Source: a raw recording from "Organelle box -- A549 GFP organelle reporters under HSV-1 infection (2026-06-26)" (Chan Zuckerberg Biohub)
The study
Live A549 human lung adenocarcinoma cells, each well carrying one GFP-tagged organelle marker, were left uninfected or given mCherry-tagged herpes simplex virus 1 (HSV-1) at MOI 3 and imaged on a spinning-disk confocal every 3 h. With this marker there are 32 infected fields (wells B6, C6) and 9 uninfected fields (well A6). Fields of one well may overlap and are not independent replicates.

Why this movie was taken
It is one infected field of a systematic collection, not chosen for what it shows, and may be uneventful. Top left: GFP-tagged CLTA, a marker for clathrin-coated vesicles (maximum projection, which may not span the cells' whole depth). Top right: label-free phase, one plane. Bottom left: the virus's mCherry, which fills infected cells, one plane. Bottom right: Hoechst (DNA), one plane. There are only 7 frames, at 0, 3, 6, 9, 12, 15 and 18 h after virus addition; cells can move, divide or detach unseen between them. Scale 0.352 µm per pixel. Fluorescence is shown at fixed contrast with gamma 0.7, and the brightest parts can saturate. Bleaching, drift and focus are uncorrected.

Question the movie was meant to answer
Do the CLTA signal, cell shape, DNA stain and viral mCherry change over 18 h after virus addition, and if so, how, when and in which cells?

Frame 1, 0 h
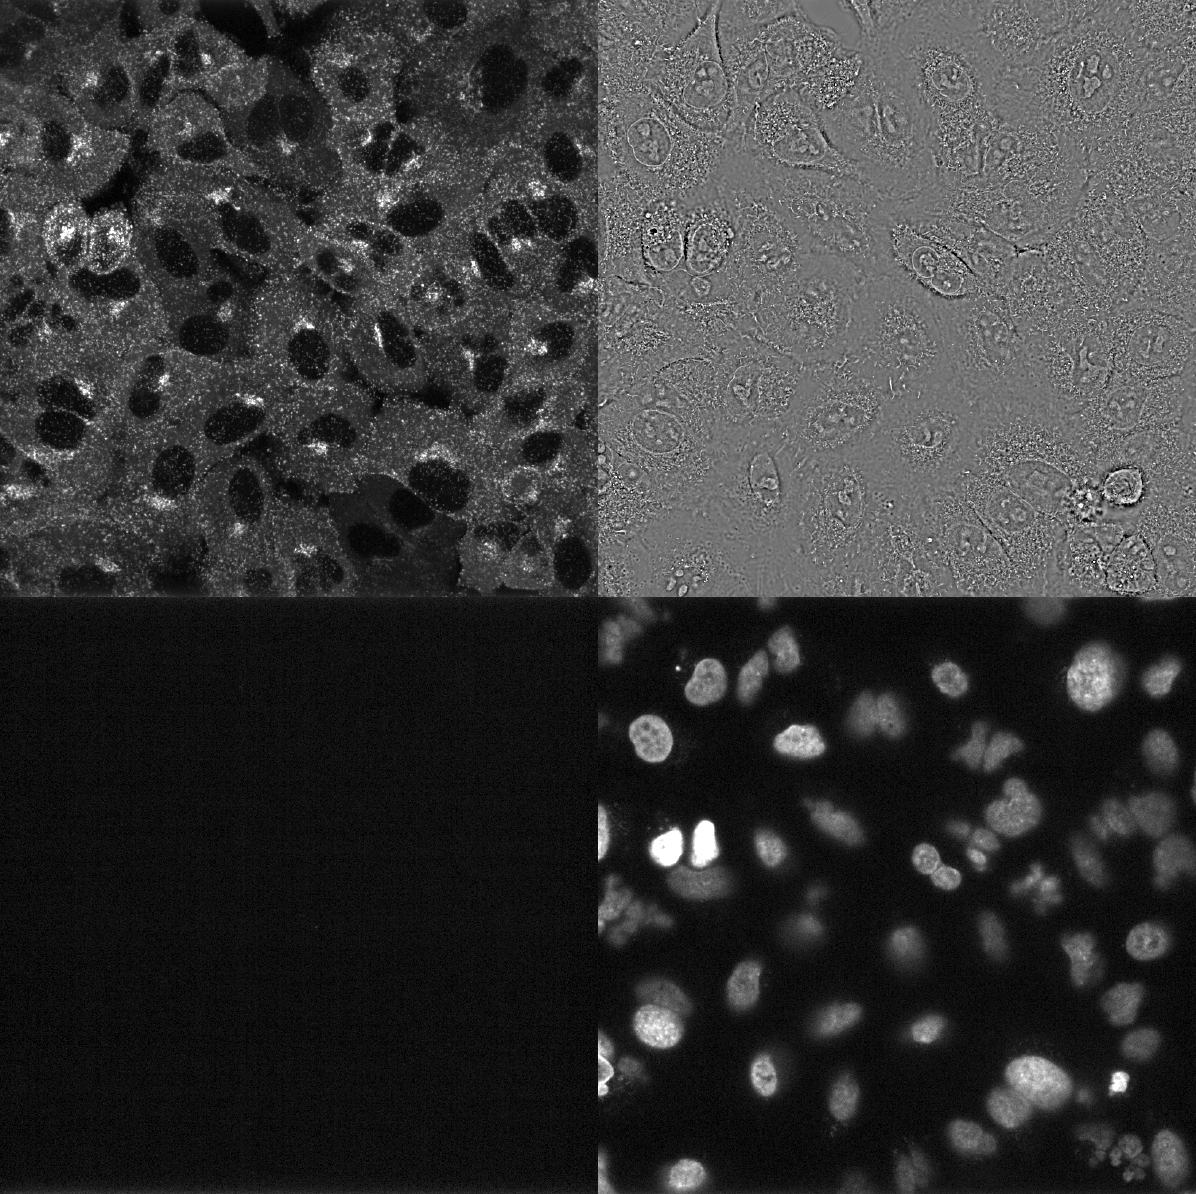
These A549 cells form a nearly continuous, flat epithelial sheet that has not yet expressed detectable viral protein, since the mCherry panel holds only background. Clathrin light chain A, with heavy chain, builds the triskelion coats that bud vesicles from the plasma membrane, trans-Golgi network (TGN) and endosomes. The marker fits that division of labour: fine puncta scattered across each cell are probably plasma-membrane pits and endosomal coats, the dense patch beside many nuclei is probably clathrin at the TGN and recycling endosomes, and the haze between them is unassembled protein, excluded from nuclei. A few cells carry dim, mostly diffuse signal, so expression or coat assembly already varies.

HSV-1 is known to deliver its genome to the nucleus, replicate there, and later use TGN and endosomal membranes for envelopment, so the juxtanuclear clathrin pool is worth watching, along with chromatin and adhesion.

The starting population is not uniform. Several nuclei are lobed or fragmented, a pre-existing abnormality that cannot be blamed on the virus; uninfected fields contain such nuclei too. Two adjoining compact cells have intense Hoechst and crowded clathrin; they may be recent daughters or stressed cells. One rounded cell holds a small, condensed block of DNA, so it may be leaving mitosis or dying; a single frame cannot separate the two. At MOI 3, about 95% of cells should receive infectious virus if it distributes randomly, but entry is not visible here.

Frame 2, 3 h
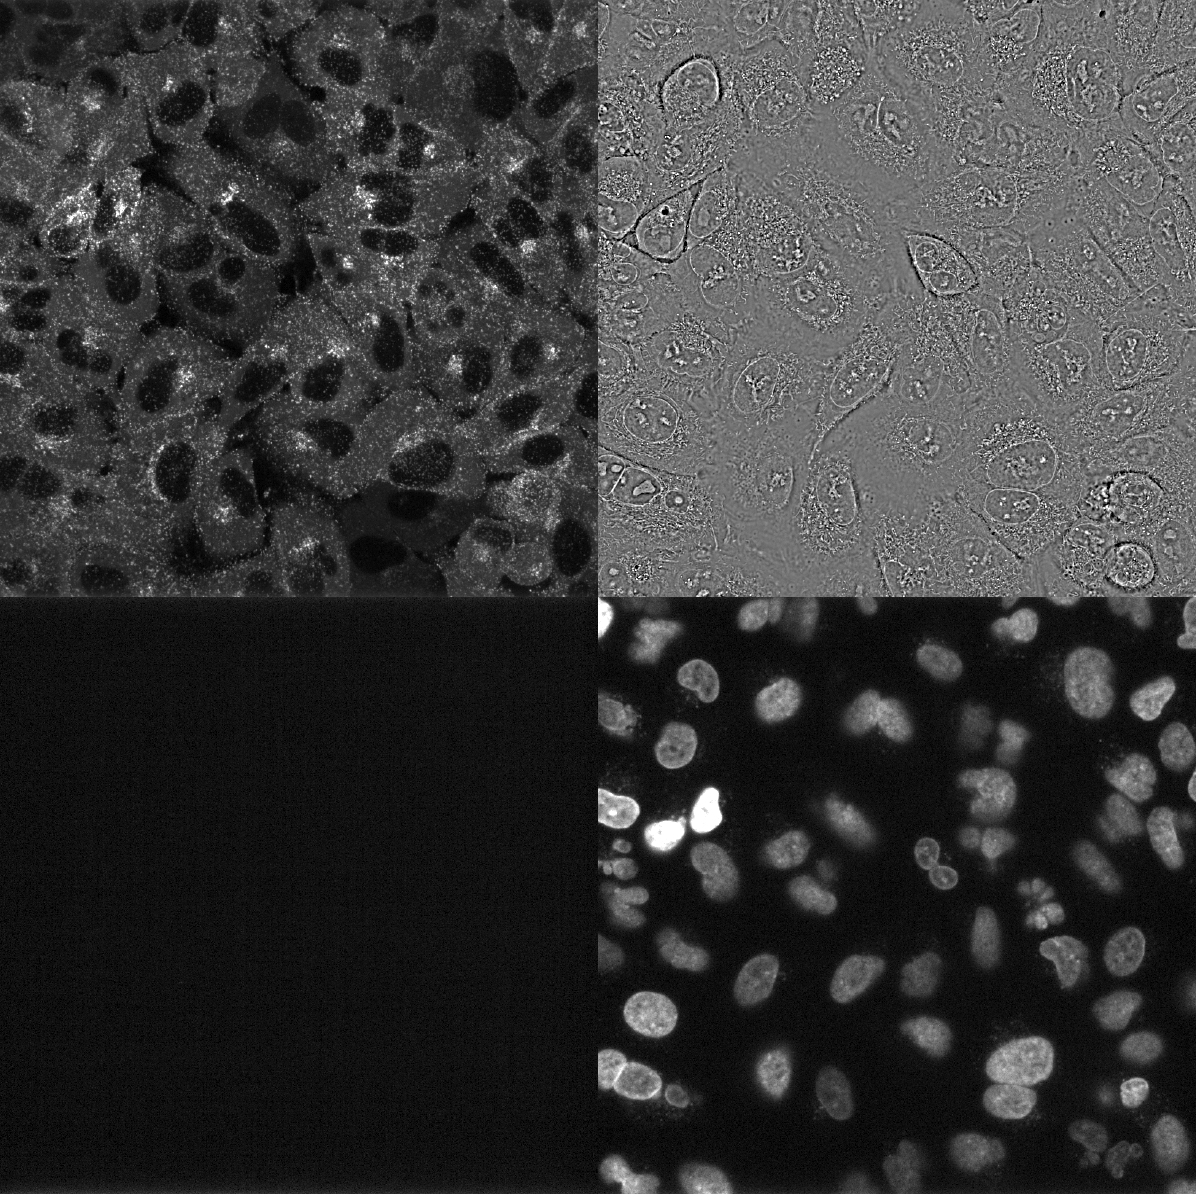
The cells have not yet accumulated detectable viral mCherry, so infection remains invisible at 3 h. HSV-1 genomes could already be in nuclei and immediate-early genes active; detecting the reporter also requires enough fusion protein to be made and its fluorophore to mature.

The sheet is still remodelling but not yet retracting. Several cells have shifted, and while narrow clefts have opened between some neighbours, others have closed, so bare area stays at about 3% of the field. That balance fits ordinary migration better than a general loosening of contacts. Most cells keep a juxtanuclear clathrin patch and scattered puncta, and the number of compact patches has hardly changed, so coat assembly and TGN organisation are not grossly disrupted. The dim, diffuse cells stay dim, pointing to a stable difference in expression.

The two compact cells have spread, one becoming angular, and their clathrin is less densely packed, although Hoechst remains intense. This favours recovery from rounding over death. Where the rounded cell with condensed DNA lay, there is now a broader cell with a larger, paler nucleus about 10 µm across; if it is the same cell, its chromatin has decondensed, as after mitosis. Sharper rims on some nuclei could reflect chromatin reorganisation, but focus has also changed.

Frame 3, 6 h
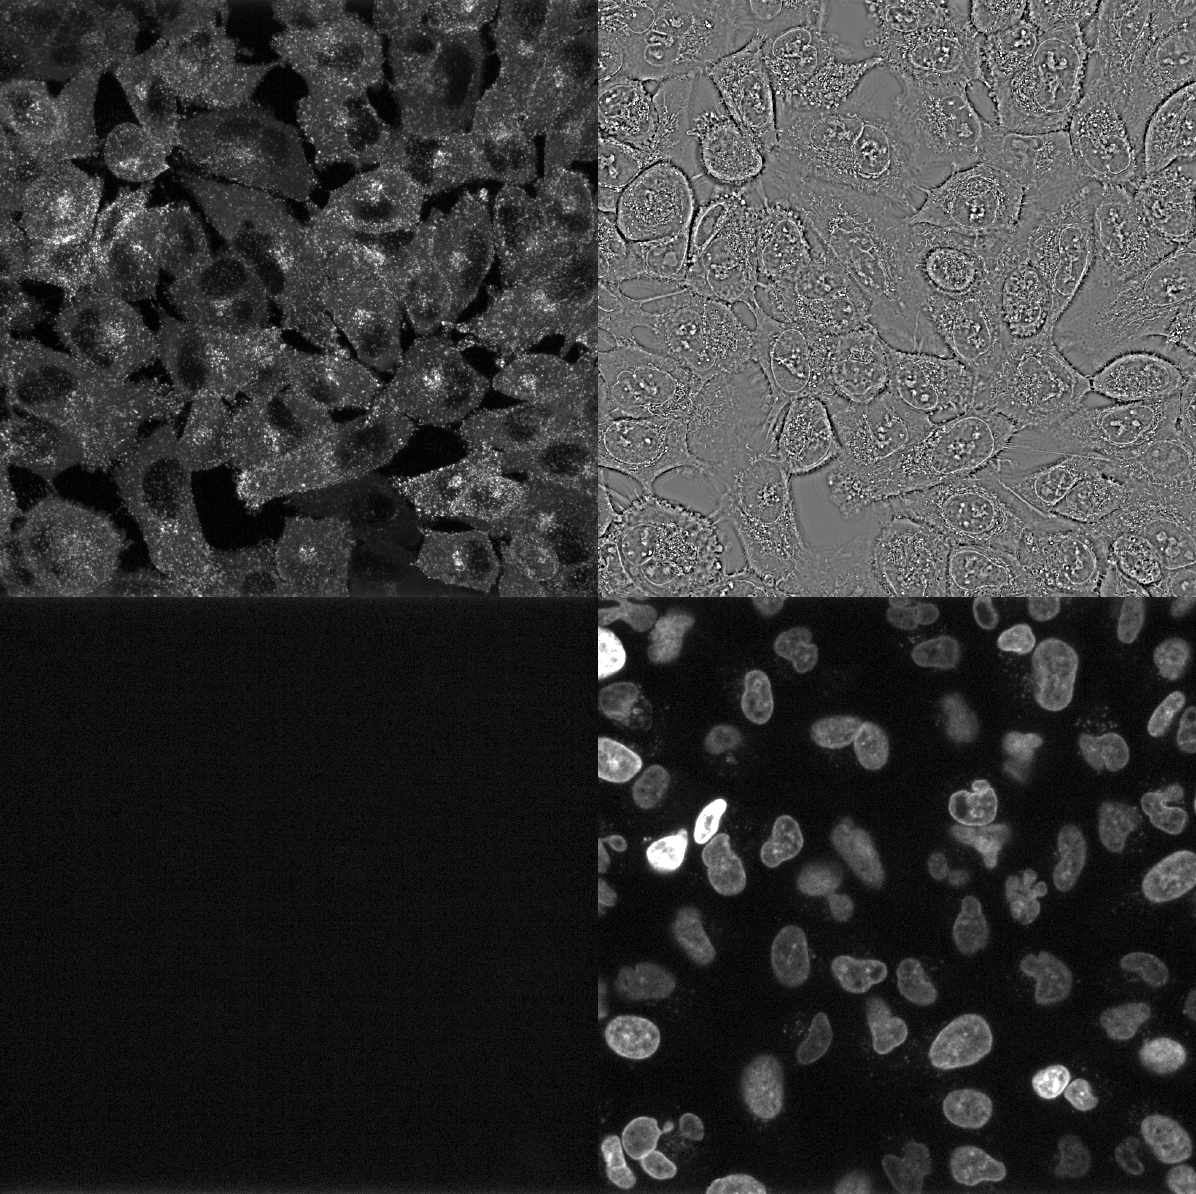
The cells are pulling in their edges and losing contact with one another, so open gaps have appeared across the sheet and bare area has risen from about 3% to 8% of the field. Many cells are now angular or spindle-shaped, with thicker margins in phase and fine fibres bridging some gaps, as expected when the cell body contracts while some adhesions hold. HSV-1 is known to remodel actin and loosen contacts, so this is probably a first cytopathic effect: uninfected fields, imaged the same way, close their gaps over the same hours. Viral expression is just starting, with mCherry barely above background in two or three cells, one of them already oval and retracted. Most retracting cells still show none, so early viral proteins may act before the reporter is detectable.

Clathrin still forms puncta and juxtanuclear patches in most cells, some patches looking more dispersed, perhaps because the cells have changed shape. More nuclei show rims, folds and dark interior areas, and nuclear interiors are now dimmer relative to their edges than in uninfected fields. Early replication compartments are plausible: in Vero cells they enlarge from about 4 h after infection and push chromatin outward (PMC6832731). Nucleoli and focus also contribute. The two intensely stained nuclei persist without fragmenting, and another bright, close pair has appeared, possibly recent daughters, although no division was captured.

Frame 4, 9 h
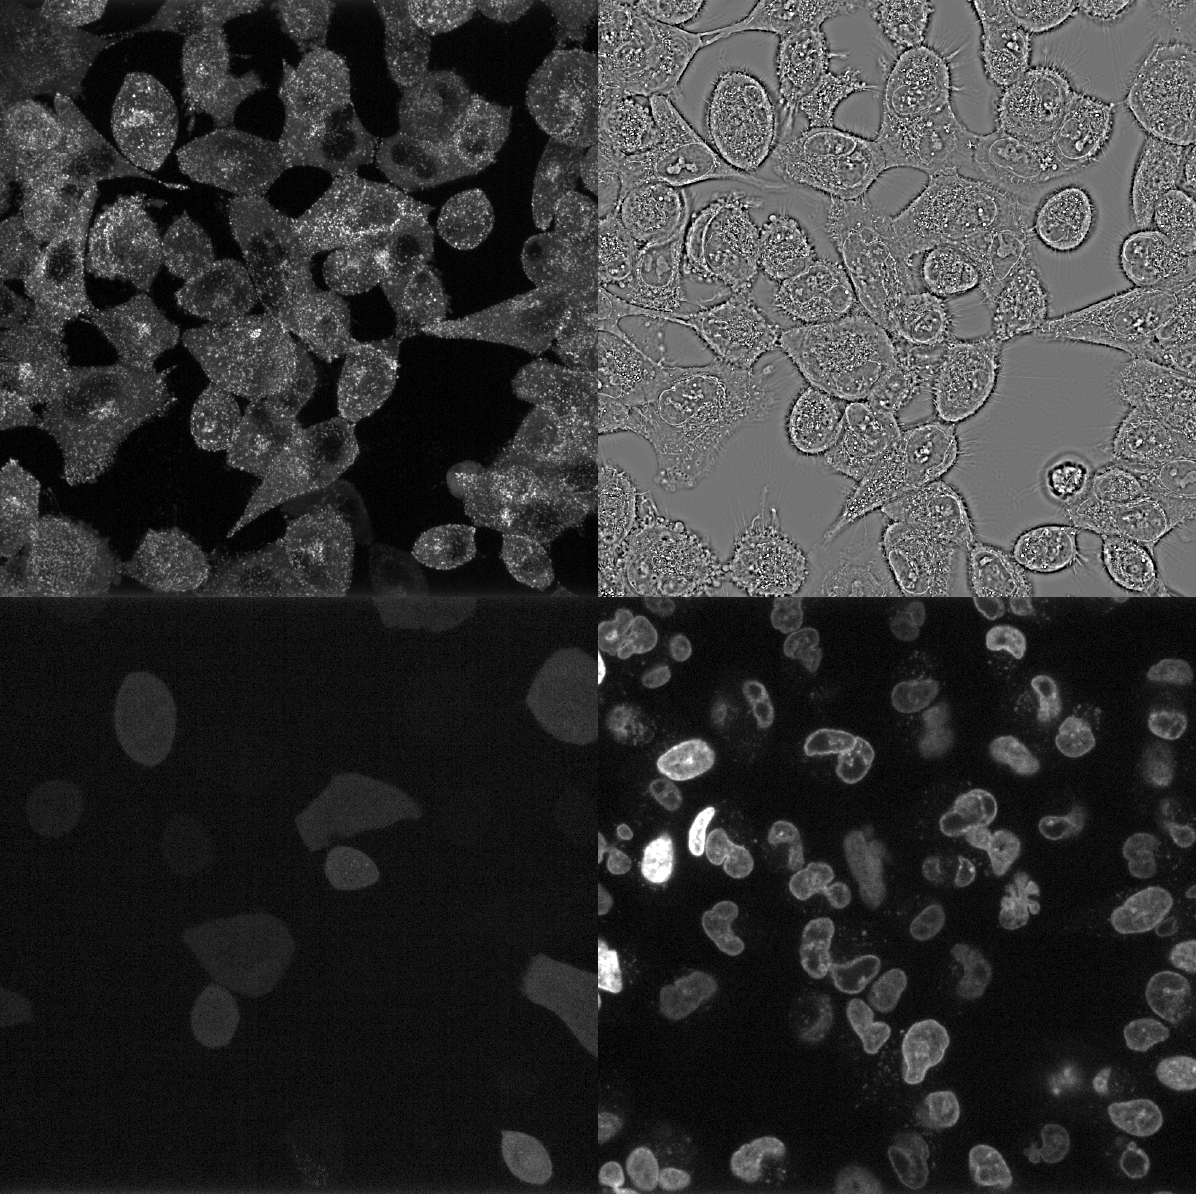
Viral gene expression is now plain in many cells: about 15 contain clear, cell-filling mCherry and some five more a faint haze, with different intensities that suggest staggered infection. Lack of signal does not yet mean lack of infection.

Retraction has accelerated, with bare area rising from about 8% to 29% of the field. The sheet has broken into clusters separated by wide bare areas, and many cells are rounded or tapered, with short retraction fibres still anchored. Uninfected fields are almost closed at this time, so actin and adhesion remodelling by HSV-1 is now the stronger explanation, though some mCherry-negative cells have rounded too.

Two cells that were separate at 6 h, one with dim and one with bright clathrin, appear to be replaced by a single broad outline with two nuclei, even mCherry and even clathrin. Early fusion is possible, but a 3 h gap leaves cell movement or overlap open.

Several mCherry-positive cells have nuclei with Hoechst-poor interiors and sharp rims, the pattern expected when replication compartments push host chromatin aside. Some negative cells share it, so it may precede detectable reporter.

Clathrin coats persist, but compact juxtanuclear patches have fallen to about half their 6 h number, which does not happen in uninfected fields; rounding or TGN reorganisation could explain this.

Where the bright nuclear pair lay at 6 h, there is now a shrunken, phase-bright cell with dim, irregular DNA. At least one of that pair was probably dying, rather than a healthy daughter.

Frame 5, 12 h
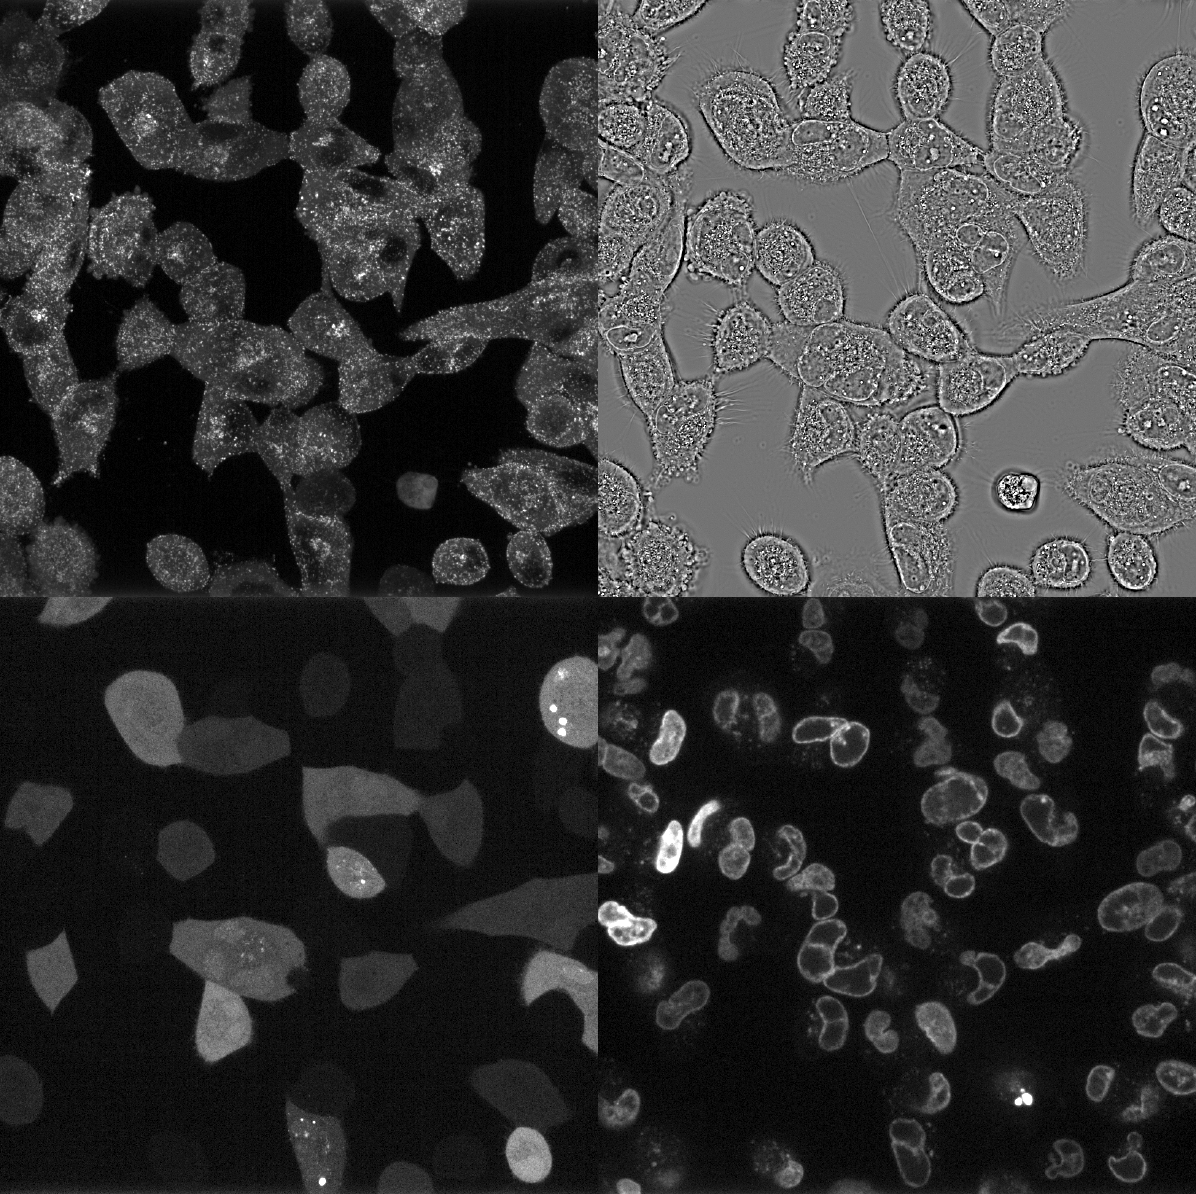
Viral gene expression is now accelerating and spreading through the population. About twice as many cells contain mCherry as at 9 h, and several of the first positives are now the brightest, so expression is staggered rather than synchronous. A few cells, mostly bright ones, have gained intense mCherry puncta. These are probably reporter aggregates or reporter in degradative compartments; the marker alone does not identify them as virions.

More nuclei, including those of mCherry-positive cells, have dark interiors enclosed by thin Hoechst rims, strengthening the case for replication compartments pushing chromatin outward.

The remaining sheet has thinned into chains joined by narrow contacts, although some formerly oval cells have broadened, so rounding is not one-way. Clathrin remains punctate even in strongly positive cells, and some keep juxtanuclear patches: productive expression has not abolished coat assembly.

The shrunken cell now has tightly condensed DNA fragments and diffuse CLTA without clear puncta, confirming death. It lacks detectable mCherry, so infection need not be the cause.

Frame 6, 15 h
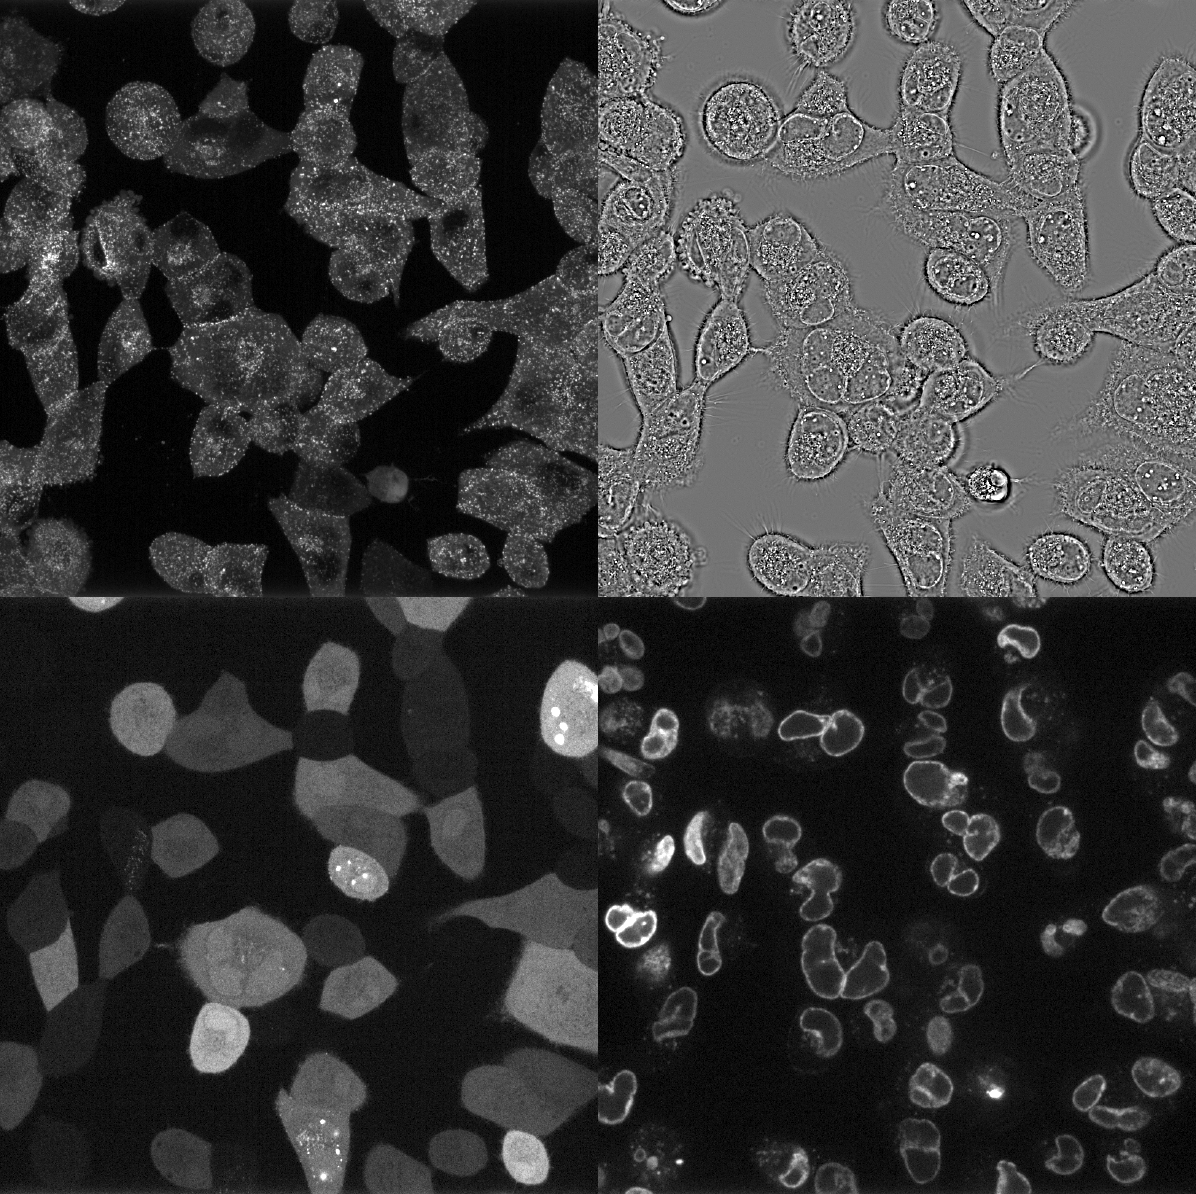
Viral expression has now reached most of the population, filling nearly nine-tenths of the cell-covered area, with mCherry rising in many established positives and newly detectable in former negatives. The wide spread in intensity still points to staggered infection. In several cells, including the large central cell with two nuclei, nuclear outlines now stand out because mCherry is about a fifth brighter inside. The reporter probably enters or is retained in nuclei, although thinner cytoplasm could contribute. Bright puncta have grown or multiplied in some cells but faded in the binucleate one, so they are not a one-way stage.

A nearly dark cell touching a moderately positive one now carries about the same mCherry, with no step between them. Fusion would do this, but other near-dark cells brightened just as fast on their own, and a clathrin step persists at the junction, so separate expression is equally possible.

Chromatin margination has advanced: two intensely stained nuclei that were more filled at 12 h now have dark, rimmed interiors, as expanding replication compartments would produce.

One broad mCherry-positive cell has rounded into a sphere, and its juxtanuclear clathrin patch has given way to scattered puncta. This probably reflects TGN dispersal or changed geometry. Its blurred DNA may simply have lifted out of focus. Compact patches have thinned out further across the field while puncta persist. Bare area, at about 39%, has stopped growing, so retraction has levelled off and some cells remain broadly spread.

